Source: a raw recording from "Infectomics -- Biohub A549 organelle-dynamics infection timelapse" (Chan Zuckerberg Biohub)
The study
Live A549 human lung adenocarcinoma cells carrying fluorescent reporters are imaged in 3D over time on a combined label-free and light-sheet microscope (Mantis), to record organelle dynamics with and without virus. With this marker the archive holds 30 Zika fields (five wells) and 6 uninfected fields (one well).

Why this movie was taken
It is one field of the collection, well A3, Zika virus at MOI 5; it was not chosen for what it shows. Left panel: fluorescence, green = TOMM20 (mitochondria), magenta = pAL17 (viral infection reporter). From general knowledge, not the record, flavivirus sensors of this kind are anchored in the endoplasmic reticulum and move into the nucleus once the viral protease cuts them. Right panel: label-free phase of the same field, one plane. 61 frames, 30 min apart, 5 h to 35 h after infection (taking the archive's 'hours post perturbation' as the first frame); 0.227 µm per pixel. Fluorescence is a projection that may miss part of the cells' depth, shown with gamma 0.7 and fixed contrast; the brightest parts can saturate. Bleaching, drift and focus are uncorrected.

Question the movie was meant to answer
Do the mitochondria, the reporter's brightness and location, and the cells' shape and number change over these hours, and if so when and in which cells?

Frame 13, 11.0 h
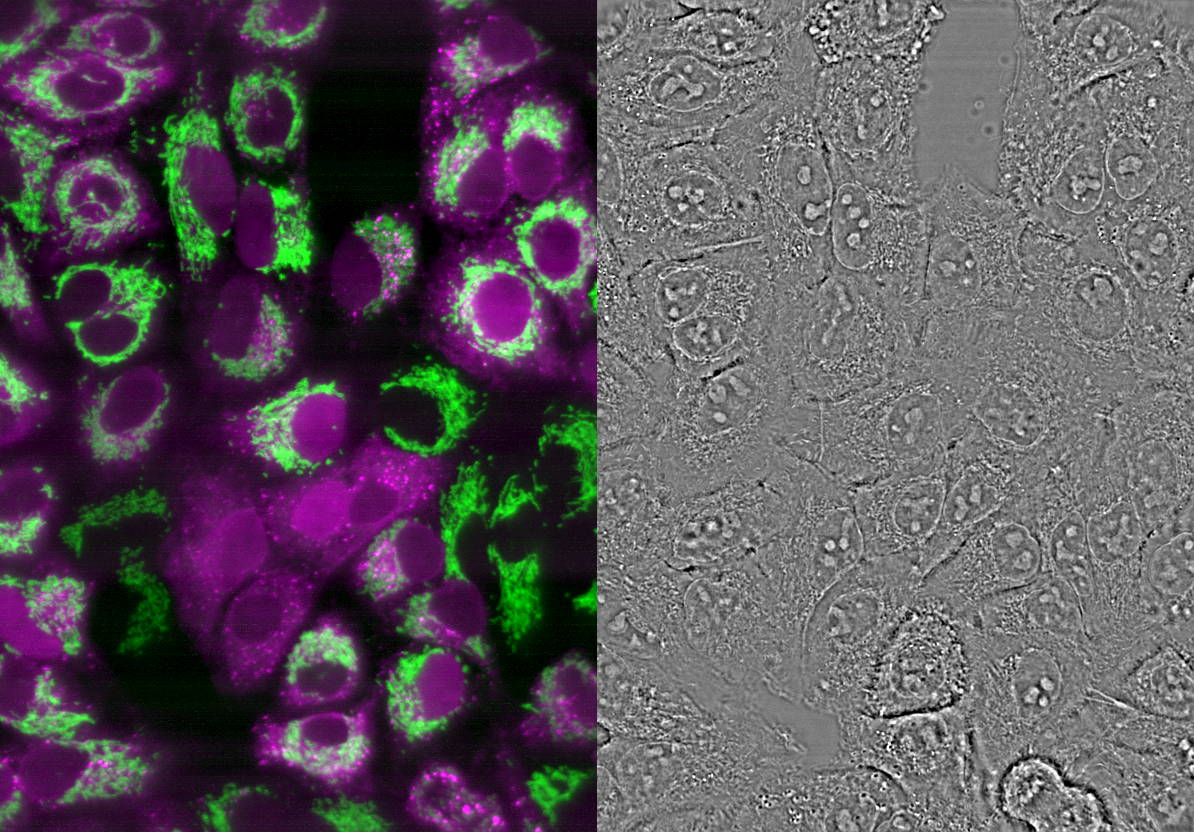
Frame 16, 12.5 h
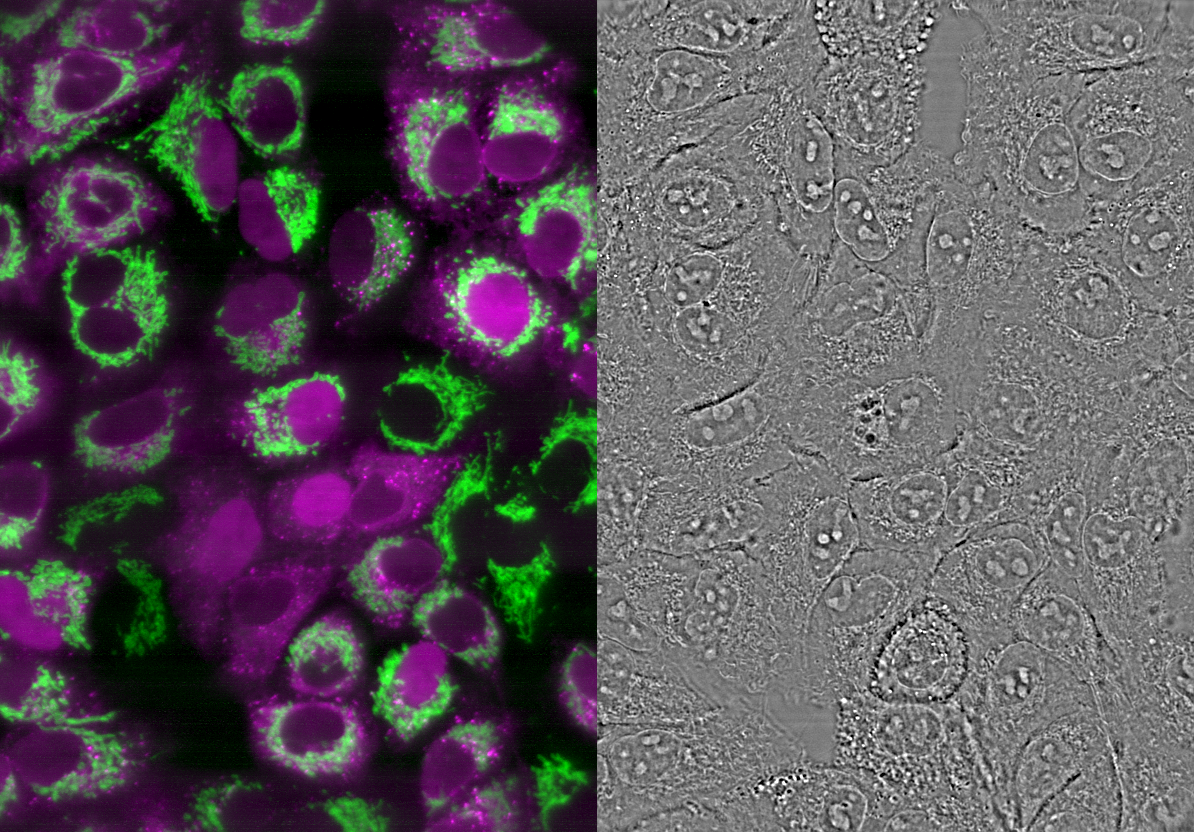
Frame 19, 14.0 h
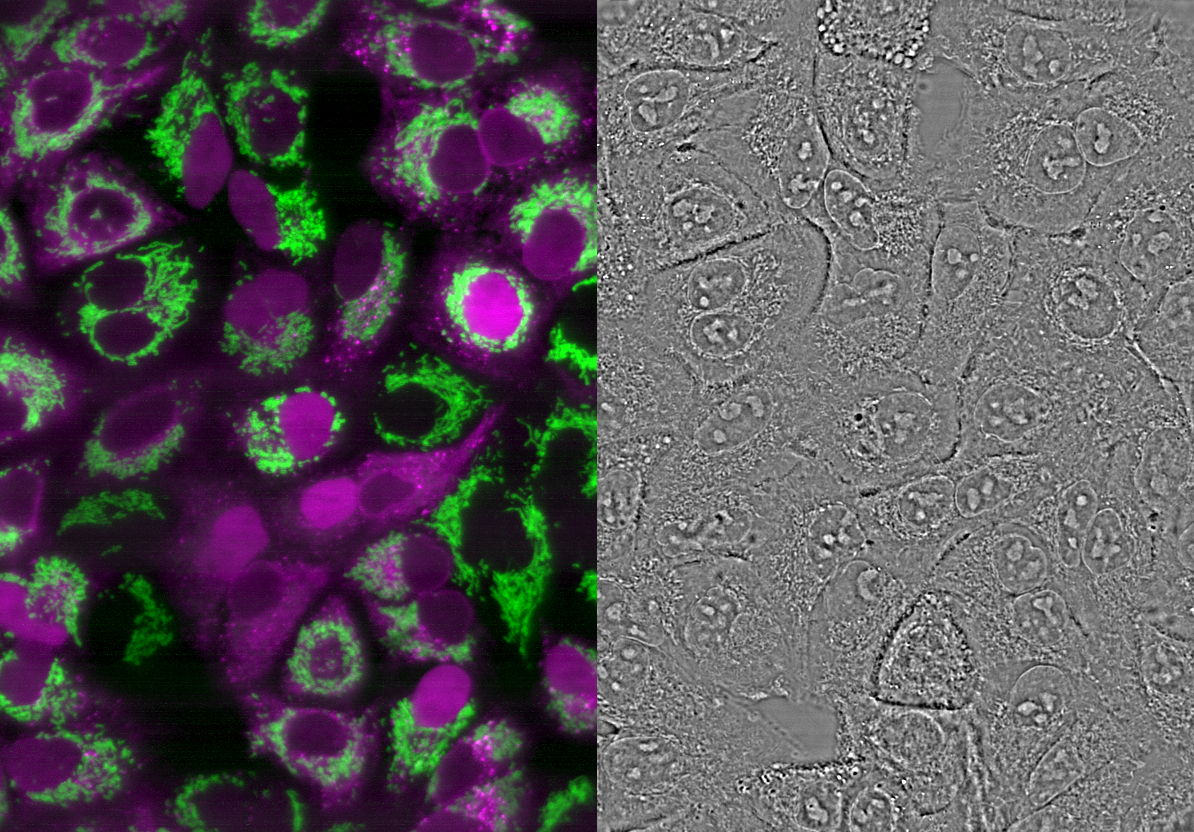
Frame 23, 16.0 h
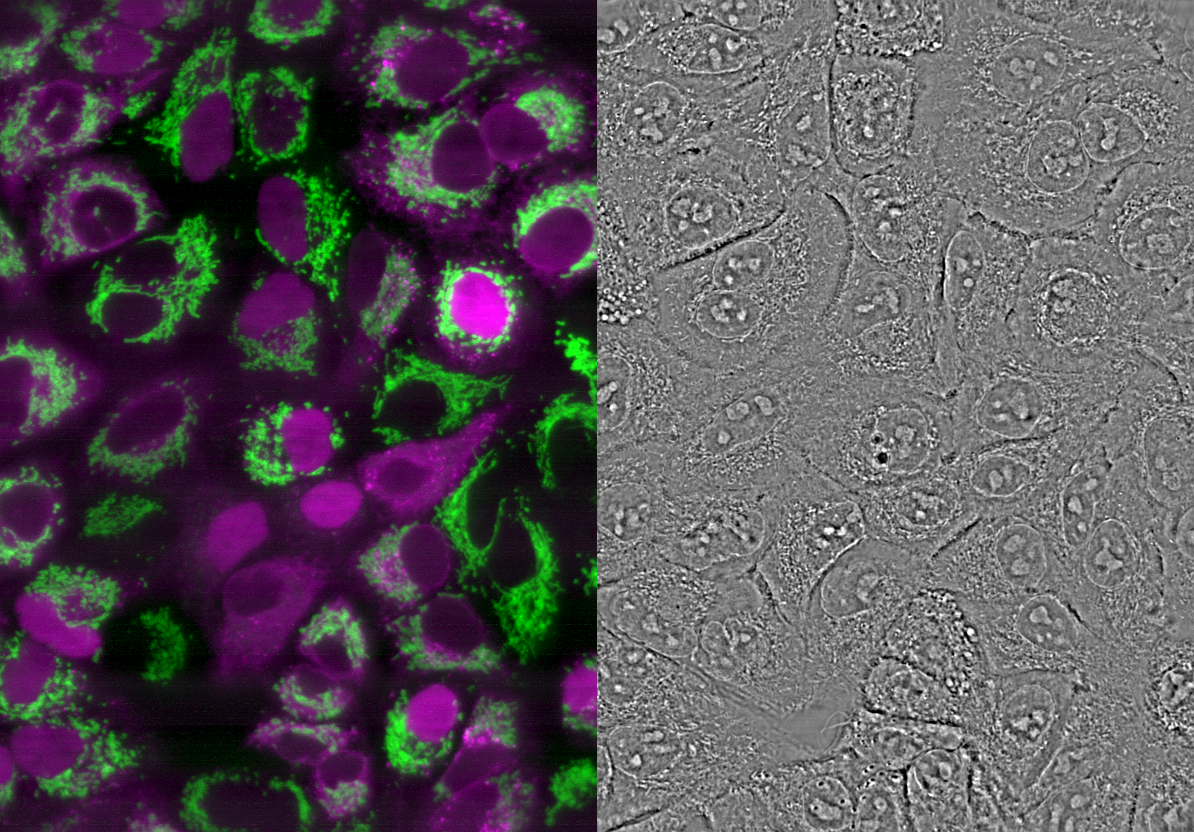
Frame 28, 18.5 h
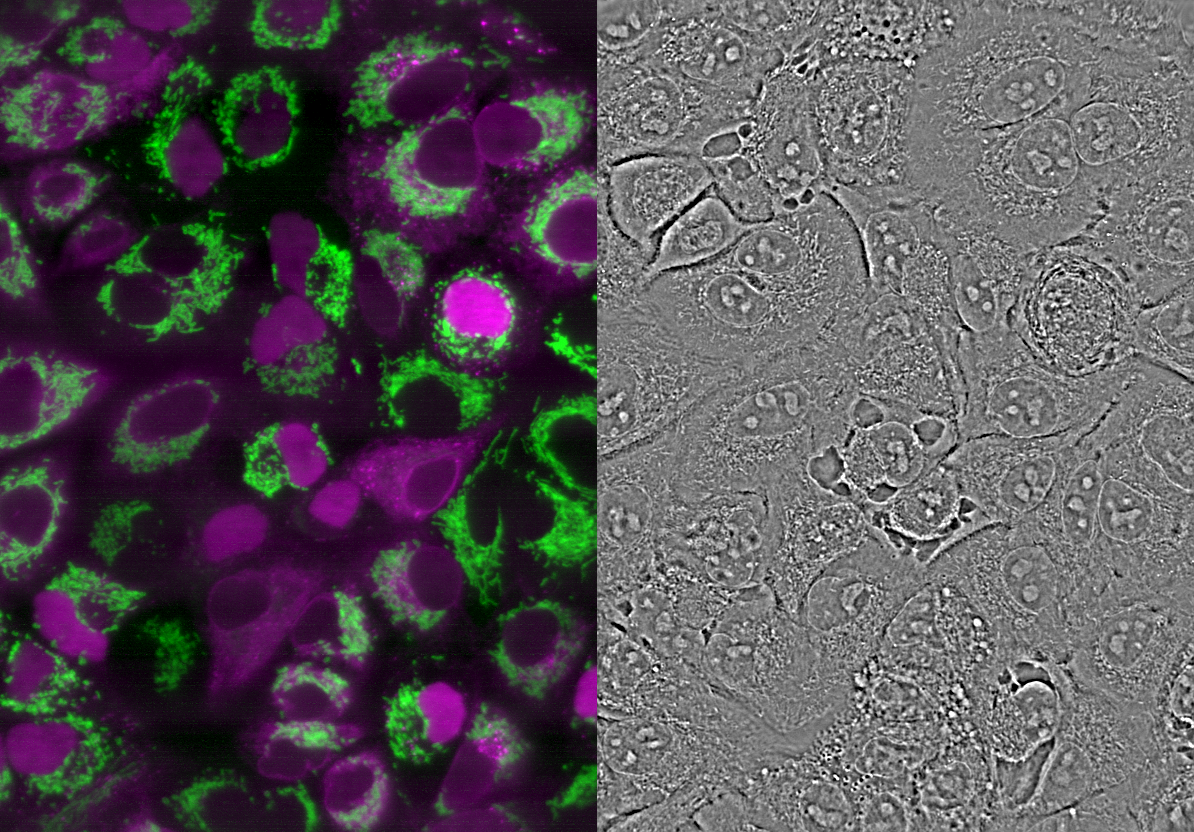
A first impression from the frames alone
Few cells respond early despite nominal MOI 5, and a second set rises about ten hours later. Seen: only about five followed nuclei rise between about 10 and 15 h, then others from about 22 h and the 28.0 h daughters after 31 h, while many reporter-positive cells never rise clearly. Known: if MOI 5 meant five infectious hits per cell on average, Poisson statistics would leave under 1% uninfected. Inference: the effective MOI on A549 is far lower, or cells differ widely in the delay to protease activity, or the later set is infected by virus released from the first. The spacing fits a second round, but broad single-round latency fits too.

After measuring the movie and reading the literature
Under half the cells respond by 18 hours
In lung cells given a nominally saturating dose of Zika virus, 66 of 164 nuclei counted in five fields had filled with the infection sensor by 18 hours; 10 later switch-on events, six of them in one field, could be spread from the first cells, but that is untested.

What decides the cause is missing. Nobody blocked spread, stained antigen or titrated virus on these cells, and my one spatial test was not significant (p 0.14). The counts below are firmer than any reason for them.

The sensor, from general knowledge, leaves the endoplasmic reticulum for the nucleus after viral protease cuts it. I measured nucleus against surrounding ring in the main field, one field from each of four other Zika wells, and one uninfected field.

The first reader saw about five early responders. At that display contrast dim nuclei vanish; brightened, a wave is plain. Detections rise from 3-5 per frame, about the false-positive level, to 18-19 at 15.5-18.5 h. By eye 16 of 39 nuclei are positive at 18 h, and 66 of 164 over five fields, 35-54% per field. The wave is clear in 3 of the 4 other Zika fields, weak in B2, and absent in the one control field.

So the central point stands in narrower form: by 18 h most cells had not tripped the sensor, though MOI 5 should leave under 1% uninfected. Poisson arithmetic gives about 0.5 productive hits per cell, but low dose, slow or refractory cells, abortive infection and sensor insensitivity cannot be told apart.

A late set exists: 10 of 59 cleaned onsets come after 18.5 h, six in the main field, four in three others, none in B4. Five main-field nuclei cross between 21 and 30 h, then the daughters of one division brighten. Whether this is a separate wave is unsettled. Cleaned onsets fit two components near 12.7 and 22.5 h better than one normal or lognormal (p 0.007), but uncleaned ones do not (p 0.45), cleaning removed the four earliest values and added a late one, a single delayed lognormal is not rejected (p 0.16), and the main field alone shows one mode as well as two. The late set is also uneven: by eye 8 of 23 negatives in the main field, 4 of 75 elsewhere.

I put second-round infection at about 45%, one skewed latency at 40%, late inoculum or cell-state change at 15%. Projection and saturation could shift single onsets, not create a wave the control lacks.

The nearest paper opened, FlavER (PMC9640912), reports dengue sensor onset near 8 h and half maximum near 14 h, so the first wave is expected. What remains is a set of Zika A549 counts and a caution about nominal dose. The next test is neutralising antibody after the first hours, scoring onsets after 19 h in every field.

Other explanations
1. One broad, skewed single-round latency: about 40%. For: delayed lognormal not rejected (Shapiro p 0.16), main field alone compatible with one mode, uncleaned p 0.45. Against: 1 onset where 6.4 expected, and the cleaned two-component fit.
2. Leftover inoculum acting late, or a cell-state change such as division letting infection through: about 15%. For: one late entry is a pair of daughters; inoculum removal is not stated. Against: a continuous tail would be expected.
3. Non-responders refractory or abortively infected rather than missed by virus: not separable from low dose; no antigen stain.
4. Sensor misses weak protease activity: possible, especially in faint cells; no independent infection marker.
5. Imaging artefact. Display gain did cause the first reader's undercount. It does not explain the wave: ratio measure, absent in the one control field. Projection could hide part of a cell or lay bright ER over a nucleus, shifting single onsets or by-eye calls; it is unlikely to empty the surrounding ring. About 0.9% of pixels saturate in frame 1, almost none by frame 11, so very early rises are poorly measured. All frames were analysed, so excerpting is not a cause.
6. Selection in cleaning: dropping the four earliest values and adding a late one favours two modes. Real, and not excluded.

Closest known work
Nearest, opened in passages: PMC9640912, FlavER, an ER-anchored NLS-tagged flavivirus protease sensor; dengue, U2OS, MOI 10, 20 h; nuclear signal from about 8 h, half maximum about 14 h on average, mock negative. Same: sensor logic, early timing, clean mock. Different: Zika in A549, 35 h, onset per cell, responding fraction at a stated dose, late responders. What is left as new is only those counts.
PMC7290367 (opened in passages): Zika in Vero, models of bulk titres using Poisson dose, multi-round at low and single-round at high dose. Same reasoning; no single cells.
PMC8402812 (opened in passages): review; picornavirus translation phase lasts 12 min to over 4 h between cells, 15-20% of infected cells at low MOI fail to start replication. Supports rivals 1 and 3 by analogy.
PMC5555676 (opened in passages): Zika strains in neural progenitors; abstract says infection efficiency differs between studies. Not live, not A549.
PMC5671993 (abstract only): herpes simplex expression onset differs by more than 3 h between cells.

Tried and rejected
Automatic dark-nucleus detection failed (marked cell gaps), so all denominators are by-eye counts by one reader, not repeated. Raw tracks gave false starts at 5-7.5 h from perinuclear spots and false late onsets from broken tracks and edge entries; the four false-start cells' true onsets were not re-measured. Two modes on uncleaned onsets: p 0.45; other four fields alone uncleaned p 0.025 but BIC 13.8 v 14.0, slightly for one; cleaned p 0.020 (log, BIC 2.1 v 1.8) and 0.007 (linear). First gap tried, 18-20.5 h: 2 seen, 5.6 expected. Distance to positive nuclei: p 0.14. Late responders among 18 h negatives, main 8/23 v others 4/75, p 0.0008: the main field was examined harder, so read as uneven, not as a well effect. Folder other7 was scripted (0-3 detections per frame) but could not be viewed; identity unconfirmed, not counted. Loss of positives late was not traced to death cell by cell.

